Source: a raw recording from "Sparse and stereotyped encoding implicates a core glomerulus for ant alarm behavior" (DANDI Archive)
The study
The authors image odour-evoked calcium signals in the antennal lobe, the brain's first smell centre, of living clonal raider ants (Ooceraea biroi). They ask how alarm pheromones are represented across its glomeruli and how alike this is between individuals.

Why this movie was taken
It is one of many recordings, each with one odour (alarm pheromone, general odorant or paraffin oil control), and belongs to the general odorant set. Not chosen for what it shows; it may be uneventful. A 60-day-old transgenic worker (ObirOrco-QF2, 15xQUAS-GCaMP6s, ie1-DsRed) expresses GCaMP6s in olfactory sensory neurons, whose axons end in glomeruli; brighter means higher calcium. 48% isopropanol is given from 2.3 to 7.3 s. Two-photon, right antennal lobe, up lateral, right anterior (picture may be rotated or mirrored). 40 volumes, 0.83 per second, 0 to 47.18 s; 0.385 µm per pixel. Left: fluorescence, dim planes brightened. Right: largest rise over the first two volumes, black 0% or less, white +242%; falls not shown. Both project 8 of 33 planes (35-140 µm deep, 15 µm apart), so depth is lost. Sideways shifts were corrected per plane; depth drift and bleaching were not. Movement or drift can cause speckle, patches or bright edges at right.

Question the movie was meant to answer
Does fluorescence in the antennal lobe change around the isopropanol stimulus, and if so where, when and for how long, as distinct from movement?

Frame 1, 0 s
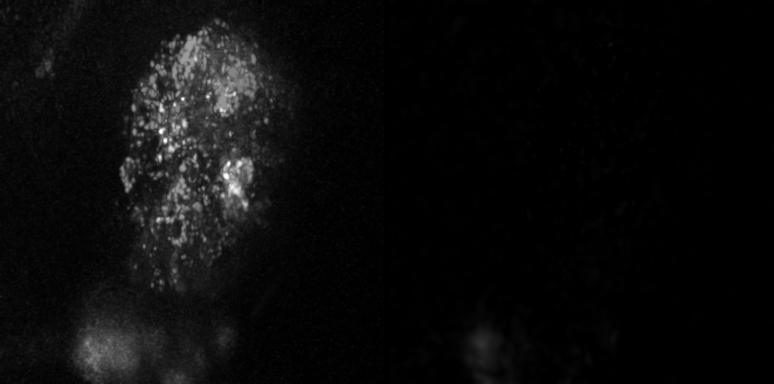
The right antennal lobe is at its pre-odour baseline, with its olfactory sensory axons dimly lit by resting calcium. These neurons have their cell bodies in the antenna. In insects generally, odorant receptors working with the co-receptor Orco open a cation channel when they bind an odour. Spikes then travel to the lobe, and calcium enters the axon terminals and triggers transmitter release onto projection neurons and local interneurons. Axons sharing a receptor usually converge on one glomerulus, and clonal raider ants have roughly 500, so an odour's identity can be read from which glomeruli become active. Orco-driven GCaMP6s therefore reports sensory input, not the lobe's output.

The labelled axons fill an oval neuropil of many small, tightly packed bright spots and clusters, brightest in a few patches. These probably reflect dense terminals, GCaMP level and overlapping depths as much as activity. The diffuse glow medial and posterior to the lobe lacks glomerular texture, and its source is uncertain.

The change map is almost black over the lobe, as expected because this volume is part of its own baseline. Its faint patch over the medial-posterior glow warns of fluctuation or movement there. Isopropanol, from 2.3 s, will test which glomeruli receive input and for how long.

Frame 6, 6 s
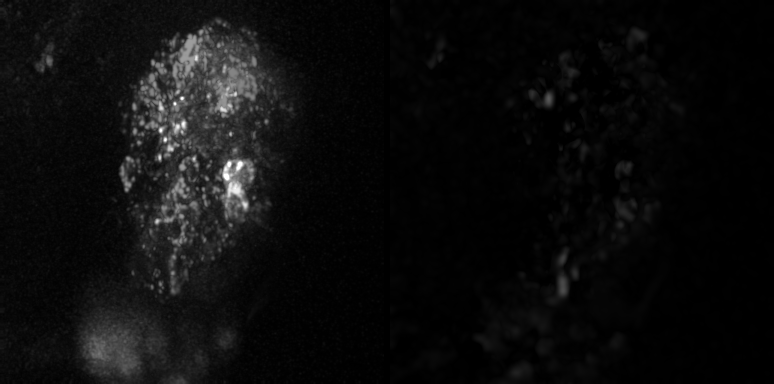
The olfactory sensory axons may now be receiving their first isopropanol-driven input. At 6 s a pair of spots in the posterior-lateral part of the lobe brightens, the stronger one from barely visible to about 60% above baseline. A lag after 2.3 s is expected, probably because odour takes seconds to reach the antenna: in other recordings of this dataset, odour responses begin at about 6 to 8.5 s.

The earlier rises look different. Weak speckle from 2.4 to 5 s spans most of the lobe, the diffuse medial-posterior glow and a small structure outside the lobe. That is too early and too unselective for receptor-tuned input, so a slight shift of the brain is likelier. By 6 s much of this speckle has faded, and the bright anterior cluster has gone from compact back to the looped shape it had at the start. The tissue has therefore nearly returned to its starting position, which makes the posterior-lateral pair harder to explain by movement. The anterior cluster is also brighter in that shape, so its axons may be gaining calcium too.

An elongated element near the lobe's medial end, faint at 4 to 5 s, jumps at 6 s. One volume cannot tell whether this is calcium or displacement. A true response should rise and fall as a fixed glomerular shape.

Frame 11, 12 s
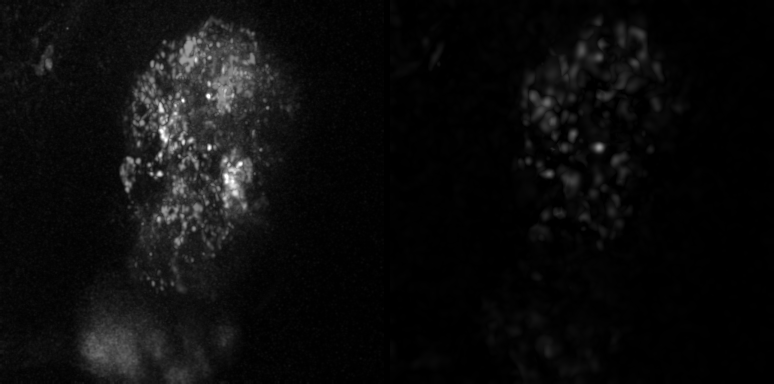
The posterior-lateral sensory axons now carry the best candidate for an isopropanol response. The stronger spot of the pair that appeared at 6 s peaks near 8.5 s, about 90% above baseline, and eases to about 70% by 12 s, holding its place. In a repeat isopropanol trial of the same ant, with little drift, spots in the same region also rose from about 6 s and peaked near 8.5 s, while a propionic acid trial showed no such rise there. Outlasting the odour is no objection: in other recordings of this dataset, calcium peaks at about 8 to 10 s, after delivery has ended. Movement may still contribute to its size.

The elongated medial element loses its rise by 7 s, one volume after its jump. GCaMP6s signals usually fade over a second or more, so a passing depth shift explains it better.

From about 10 s a slow tissue drift builds on top. Small rises spread across much of the lobe, including one bright central spot by 12 s, while the anterior cluster changes from looped to compact and the structure outside the lobe shows a thin, edge-like rise. Different axon terminals are probably entering the sampled planes, although some odour-driven calcium could be mixed in.

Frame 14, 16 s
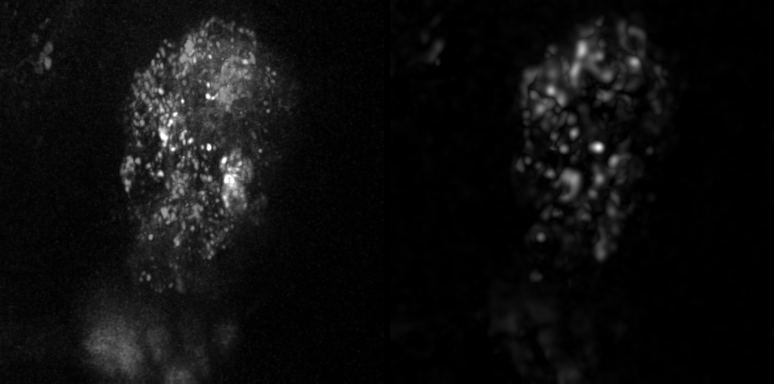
The olfactory sensory axons show their widest brightening so far, and it looks mainly like tissue drift, because the lobe's whole pattern of spots is being replaced at the same time. Rises change little from 12 to 13 s, then strengthen through 15 and 16 s, especially laterally, at the central spot and in a curved element medial-posterior to it. Isopropanol at this dose can evoke very broad input in young clonal raider ants, but much less in two-month-old ants (PMC11265976), and responses in other recordings of this dataset begin several seconds earlier. A late odour contribution is therefore possible but not the simplest reading.

Shape changes support drift: a faint rounded patch toward the medial end narrows to a dot, the anterior cluster is redistributed again, and the structure outside the lobe brightens too. Different terminals are probably entering the sampled planes.

At the posterior-lateral pair, raw fluorescence of the stronger spot falls steadily from 12 to 16 s, as a fading isopropanol response would, but new neighbours are appearing around it, so drift could also dim it. The central spot stays compact and in place while growing, so its axons could be gaining calcium spontaneously, but a terminal moving into focus would look the same.

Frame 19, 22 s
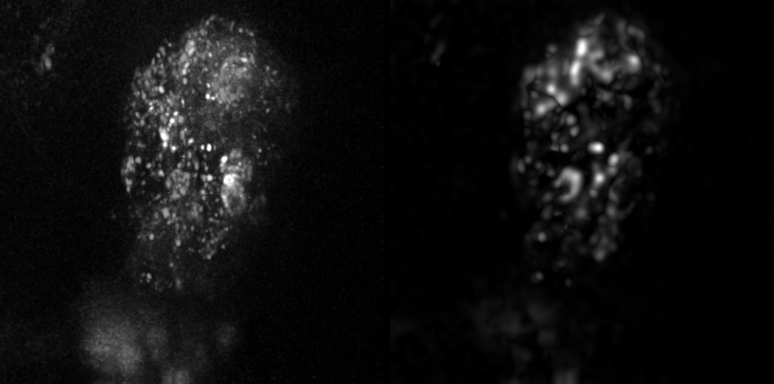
The sensory axons have settled into a new fluorescence pattern instead of returning to baseline, which makes a lasting change in tissue position likelier than an isopropanol response. After a last step up from 16 to 17 s, the lateral streak, the central spot and the curved element hold nearly constant shape and strength through 22 s, almost 15 s after the odour ended. Receptor-driven calcium should be decaying by now, although tonic firing in a few axons could also hold steady.

The curved element is now a clear hook, as expected if one side of a glomerulus has moved into the sampled planes. Spots at the anterior cluster and a small medial patch brighten at 17 s, weaken at 18 s, recover at 19 s, then fade. This volume-to-volume flicker, shared by separate places, suggests small brain movements on top of the drift. The central spot's stability weakens the idea of a brief spontaneous calcium burst there.

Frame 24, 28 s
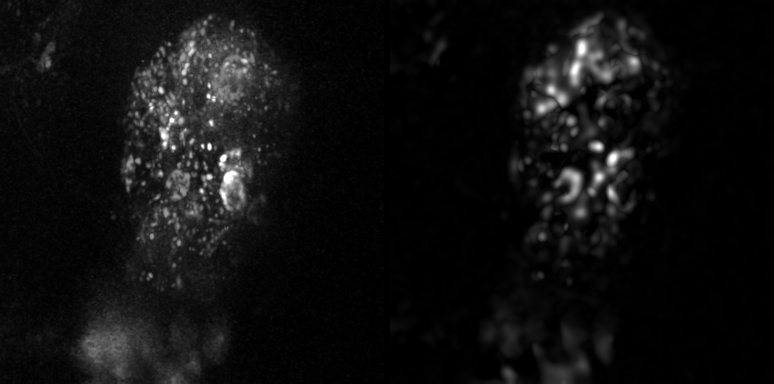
The sensory axons keep their shifted pattern more than 20 s after isopropanol ended, with brief movements of the tissue probably superimposed. The lateral streak, the central spot and the hook barely change from 22 to 28 s, so they show neither renewed input nor the decline expected of an odour response.

The diffuse medial-posterior glow flares at 24 s and is mostly gone one volume later, while its bright region moves posteriorly. Displacement explains this better than calcium, because GCaMP6s signals usually decay more slowly and this region has no glomerular texture.

The lateral spot of the anterior cluster also rises at 24 s, eases, then rises again by 28 s, as the cluster opens into a clearer oval loop. This probably exposes a different section of its terminals, though spontaneous firing could contribute. A spot just medial to the hook peaks at 27 s and weakens at 28 s, while a more medial patch fades, partly returns and fades again: flicker, not sustained input.

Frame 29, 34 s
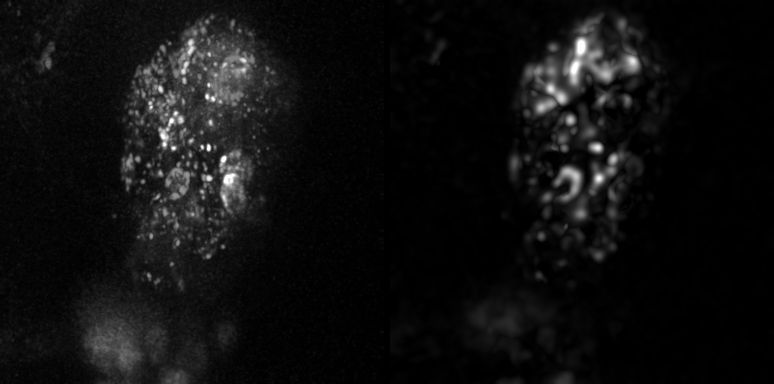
The ant's brain probably moves back and forth briefly and then rests in a slightly different position, with no sign of new sensory input. The anterior cluster's axons and the non-glomerular medial-posterior glow switch together: the cluster's lateral spot and loop edge, along with patches of the glow, are strong at 28 s, weak at 29 s, strong again at 30 s and weak at 31 s. GCaMP6s usually decays too slowly for such full swings, and sensory firing would not explain the glow joining in. This weakens the 28 s suggestion that spontaneous firing contributed to that spot.

By 33 to 34 s these paired swings have paused, although the spot just medial to the hook brightens again at 34 s, so the tissue is probably not quite still. The cluster's loop has broken up around a compact bright core, and a faint ring has appeared beside its lateral spot, probably as another section of terminals enters the planes.

The hook, central spot and lateral streak hold steady throughout. Planes are scanned in sequence, so a brief movement could spare their depths. Their axons still show no decay 27 s after isopropanol ended.

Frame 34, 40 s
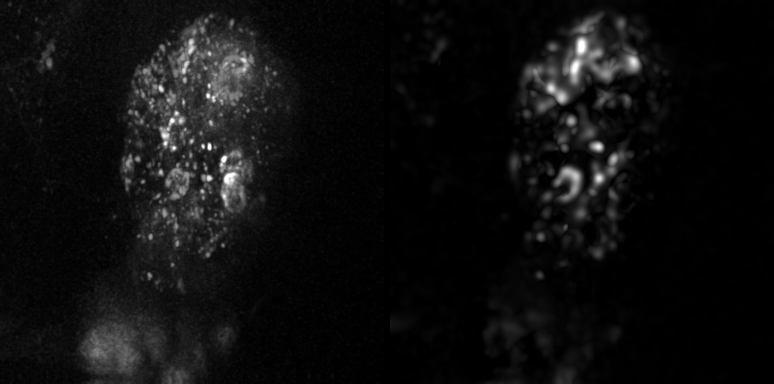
The ant's brain keeps making small movements, and the sensory axons show no new or declining odour input. The spot just medial to the hook is strong at 34, 36 and 39 s, slightly weaker at 35 s and clearly weaker at 38 and 40 s, while the lateral spot of the anterior cluster swings the opposite way, peaking at 35 and 38 s. Terminals at different depths would trade places like this as tissue moves through the sampled planes, and GCaMP6s usually decays too slowly to follow such swings. Contractions of muscle or of vessels carrying haemolymph might drive them, but volumes 1.2 s apart cannot reveal the true rhythm.

The non-glomerular glow also flares, mostly in its posterior part, at 38 s and collapses by 39 s, and the faint ring by the cluster has gone by 35 s.

The hook, central spot and lateral streak persist almost 33 s after isopropanol ended, as expected from a lasting shift in position, though steady tonic calcium cannot be excluded.

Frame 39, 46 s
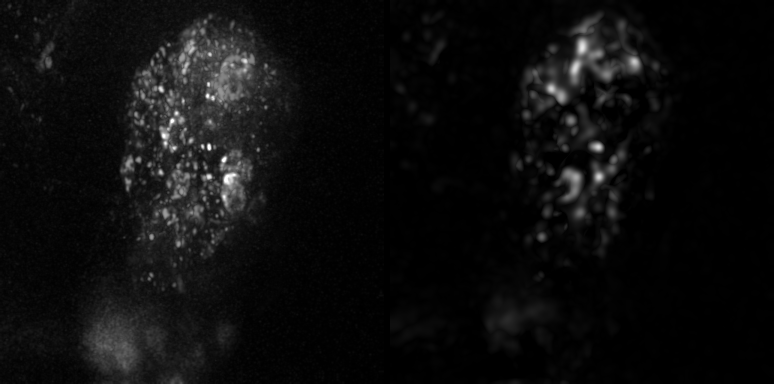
The sensory axons lose part of their long plateau, probably because the ant's brain shifts again rather than because an odour response is finally decaying. The hook and lateral streak hold through 44 s, then weaken by 45 s and stay weaker at 46 s, about 38 s after isopropanol ended. The hook thins and its medial end shortens, while the rounded glomerulus-like outline at the same site breaks up in the raw fluorescence. The lobe's fine texture also turns slightly back toward its starting pattern at 45 s, as a partial return of the tissue would produce. A calcium decline should dim such a structure without reshaping it, and bleaching should be more gradual. This weakens the tonic-calcium alternative in the 40 s note, at least for the hook. The central spot remains bright, so depths may not shift equally.

Smaller movements also continue: the spot just medial to the hook is weak at 41 and 42 s, strong at 44 s, almost lost at 45 s and back at 46 s, and the non-glomerular glow flares at 45 s and mostly fades by 46 s. None of this resembles odour-driven input, which in this recording could only plausibly be the much earlier posterior-lateral rise.

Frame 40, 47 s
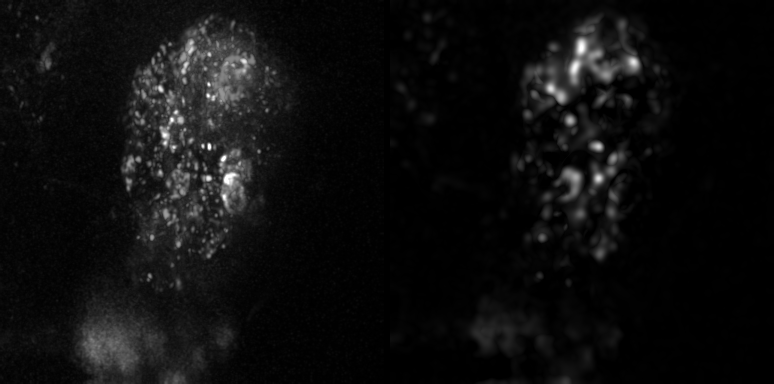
The sensory axons end the recording in the shifted pattern, almost 40 s after the odour stopped, with no renewed input. The central spot and the reduced hook change little from 46 to 47 s, so the hook's axons show neither recovery nor further decline after their earlier step down. The lateral streak partly recovers instead, which a fading odour response would not do.

Small brain movements probably continue. The spot just medial to the hook weakens slightly, while a lateral spot of the anterior cluster strengthens, faint arcs appear along the cluster's edge, and a patch brightens at the lobe's anterior-medial end. The non-glomerular glow spreads and changes shape at the same time. Such mixed gains and losses fit different axon terminals entering the sampled planes better than new sensory input.

The posterior-lateral rise from 6 s remains the one probable isopropanol response; other weak or brief signals cannot be separated from motion here. Tracking each glomerulus in depth, with a motion reference independent of calcium and repeated trials, could do so.

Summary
Olfactory sensory neurons carry odour information from the antenna to the antennal lobe, where their axons end in glomeruli. Odour-driven spikes should raise calcium in particular terminals, and GCaMP6s reports this as fluorescence in the sensory input, not the lobe's output.

The terminals began dimly lit at rest. Weak, scattered rises at 2.4 to 5 s also lay outside the lobe and went with a small shift of the tissue. At 6 s the tissue had nearly returned to its starting position, and a posterior-lateral pair of spots brightened; the stronger one peaked near 8.5 s and then eased. This is the best candidate for isopropanol-driven input. An elongated medial element jumped at 6 s but was gone by 7 s. From about 10 s the lobe drifted, and the broadest rises built up through 16-17 s. A lateral streak, a central spot and a hook then persisted, with the hook and streak stepping down at 45-46 s. Other terminals and the non-glomerular glow flickered between volumes. Lasting displacement with smaller movements on top probably explains most late changes, although tonic or spontaneous calcium could contribute in places.

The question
Probably yes, but only in a small region. A posterior-lateral pair of spots rises at 6 s, peaks at about 90% above baseline near 8.5 s and eases by 12 s. Three things support calcium: the tissue was close to its starting position when it began, other recordings of this dataset show odour responses starting at about 6 to 8.5 s, and a repeat isopropanol trial of this ant shows spots in the same region rising and peaking at the same times, whereas propionic acid does not. The exact match of glomeruli between trials is not proven. A small response fits reports that 48% isopropanol drives far weaker lobe-wide input in two-month-old than in young ants (PMC11265976).

The strongest changes come later, in lateral, central and anterior parts of the lobe. The 12 and 28 s frames show this growth, and the 40 and 47 s frames its persistence. Replacement of the lobe's fine pattern, reshaping of the anterior cluster and hook, and changes outside the lobe favour movement, as do the swings at 28-31 s. Its decay cannot be followed cleanly once drift begins, and inhibitory responses could be missed because falls are not shown.

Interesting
1. Some terminals form rounded outlines, clearest around the hook at 28-40 s and in a lateral-anterior patch. Sensory axons may concentrate at the glomerular rim, as known in honeybees. Confidence is low to moderate, because projection mixes depths. Dense confocal stacks with synaptic staining could test this.

2. The anterior cluster is much brighter than most of the lobe even before odour, and it brightens by roughly a tenth at 6-8 s while close to its starting shape. Its axons might fire tonically, express more GCaMP or be densely packed, and might also sense isopropanol. The resting brightness difference is certain, its cause unknown, and the brief rise is only suggestive. A calcium-independent marker in the same axons, and silencing antennal input, could separate these.

3. The brain seems to move on two timescales: a slow shift from about 10 s, mostly settled by 17 s, and volume-to-volume swings, with neighbouring spots alternating at 34-40 s. Muscle or haemolymph pumping might drive the swings, and odour or airflow might trigger the shift. Movement is well supported, its source a guess. Fast single-plane imaging while filming the antennae and mouthparts, with repeated oil and no-odour trials, could test both.

